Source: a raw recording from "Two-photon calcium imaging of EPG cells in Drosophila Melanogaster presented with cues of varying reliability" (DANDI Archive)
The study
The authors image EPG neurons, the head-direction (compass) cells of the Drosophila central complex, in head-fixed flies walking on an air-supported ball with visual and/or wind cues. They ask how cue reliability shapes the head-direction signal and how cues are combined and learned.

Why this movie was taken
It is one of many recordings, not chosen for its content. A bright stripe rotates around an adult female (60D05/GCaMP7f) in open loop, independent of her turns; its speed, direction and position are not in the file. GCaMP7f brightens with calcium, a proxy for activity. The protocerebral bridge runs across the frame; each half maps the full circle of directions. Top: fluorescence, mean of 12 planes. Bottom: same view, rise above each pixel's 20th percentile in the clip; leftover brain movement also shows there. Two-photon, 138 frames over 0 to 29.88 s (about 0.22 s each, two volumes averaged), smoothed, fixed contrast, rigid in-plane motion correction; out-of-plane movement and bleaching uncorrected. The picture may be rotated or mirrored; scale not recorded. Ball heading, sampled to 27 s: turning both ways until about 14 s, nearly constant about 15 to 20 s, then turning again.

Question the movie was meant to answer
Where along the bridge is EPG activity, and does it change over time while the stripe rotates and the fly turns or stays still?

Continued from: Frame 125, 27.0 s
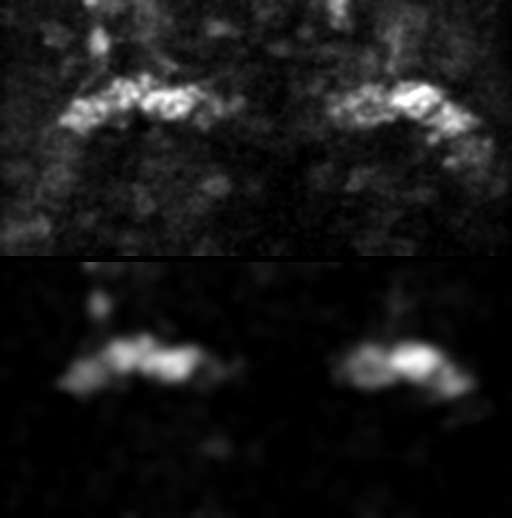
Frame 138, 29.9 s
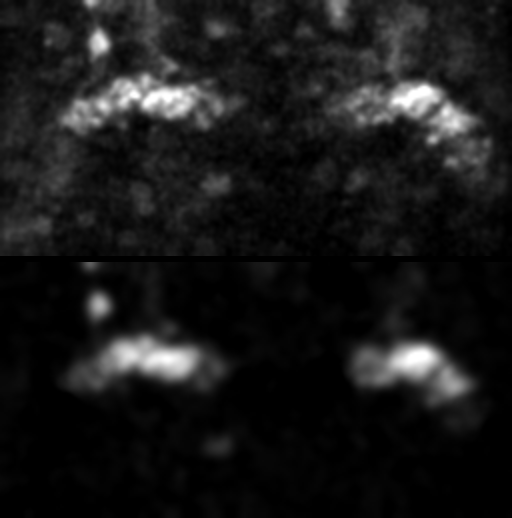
The compass bump makes two more swings, then settles forward of mid-map. By 27.9 s EPG activity has slipped back: the second half's lateral glomerulus loses most of its signal as its near-medial ones brighten, and the first half's outer glomeruli strengthen while its inner mid-bridge peak weakens. By 28.4 s both copies have returned, but by 28.8 s they slip back again: the second half's lateral glomerulus falls to about a third and the first half's outer glomeruli recover. They are forward once more by 29.0 s and then mostly hold, with a small further advance around 29.4 s, when the first half's neighbour toward the midline and the second half's outermost glomeruli join weakly. One heading signal still fits.

The second half's outer mid-bridge glomerulus stays bright throughout, so each swing shifts the bump's flanks by about one glomerulus without replacing its core. The ball record ends at 27 s, so neither a turn nor stillness can be matched to the swings or the hold, and the stripe's course remains unknown.

The swelling on the first half's process is brighter by 29.9 s although that half's outermost glomeruli have dimmed, which weakens the link proposed at 27.0 s unless it lags or belongs to the still-active outer mid-bridge.

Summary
EPG neurons hold heading as a single activity bump, copied into both halves of the bridge. In other work, recurrent excitation and broad inhibition maintain it while turning signals and visual ring neurons move it. Here the copies mostly shifted the same way along both maps. The bump hovered near the seam from 0 to 5.5 s, briefly weak and broad at 5.5 s, then advanced in steps to mid-map by 8.3 s and about a quarter circle farther by 10.9 s, with short backward swings between 11.6 and 13.3 s. As ball heading became nearly constant, the mid-map peak faded (14.6 to 15.5 s). Activity then moved with little filling of intermediate glomeruli, was spread along nearly the whole bridge at 16.6 to 17.0 s, straddled the seam by 17.7 s, and slid on. It sharpened near 20 s, before much turning, and leapt to mid-map by 21.4 s as turning resumed. It then swung by about two glomeruli until 24 s and about one afterwards, holding from 29.0 s. Net travel was about 1.7 circuits, if the 15 to 17 s shift ran forward.

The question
The movie answers this partly. It clearly shows where activity is and that it changes: near the seam at 0.0 and 17.7 s (medial in the first half, lateral in the second), broad at 5.5 s, and mid-bridge at 10.9 and 29.9 s. The bump does not simply follow the ball. From 8 to 15 s the fly turned about 360 degrees one way while the bump advanced only about 85; from 15 to 20 s she hardly turned while it moved about 230 (if forward). Turning may still nudge it: in 15 of the 20 seconds with at least 10 degrees of turn, the bump moved in the sense opposite to ball heading, a weak relation (rank correlation -0.44, p about 0.05) with the same sign in another recording of this fly and in a closed-loop fly. Nor does it circle steadily as a stripe-following bump might; in another fly with a rotating stripe it did, about once every 3.8 s. The stripe remains a plausible driver from 15 to 20 s, but its course is unknown and internal drift is possible. The weak, broad patterns (5.5, 15.5 to 17.0 s) do not give one clear position, and out-of-plane movement is uncorrected.

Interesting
1. Activity relocates from mid-map to the seam at 15.5 to 17.4 s, passing through a nearly flat state rather than sliding. This could be an attractor jump under visual drive. Moderate confidence in the pattern, low in the cause and direction. Test: align many recordings to stripe position, and silence ring neurons.

2. The bump is weaker while the fly is not turning. At similar positions near the seam, the leading peaks at 17.7 s are about 40% below those at 0.4 s, and strength recovers with turning, so neither map position nor bleaching explains it. Sharpness does not follow the same rule: the bump is compact at 17.7 and 20.5 s without turning. In other work bump amplitude scales with rotational speed, partly through dopamine (PMC9729112). Another fly was also dim until she turned, but a second recording of this fly shows no such difference in its few non-turning seconds. Moderate confidence. Test: compare turning and non-turning periods at matched bump positions, with ExR2 neurons silenced.

3. The bump lingers twice around the same mid-map headings (8 to 15 s, 21 to 30 s), the first time through a full turn of the ball. This could be a preferred heading, or turning and stripe drive cancelling. Confident in the dwell, low on cause. Test: compare with ball velocity and stripe angle, then repeat in darkness.

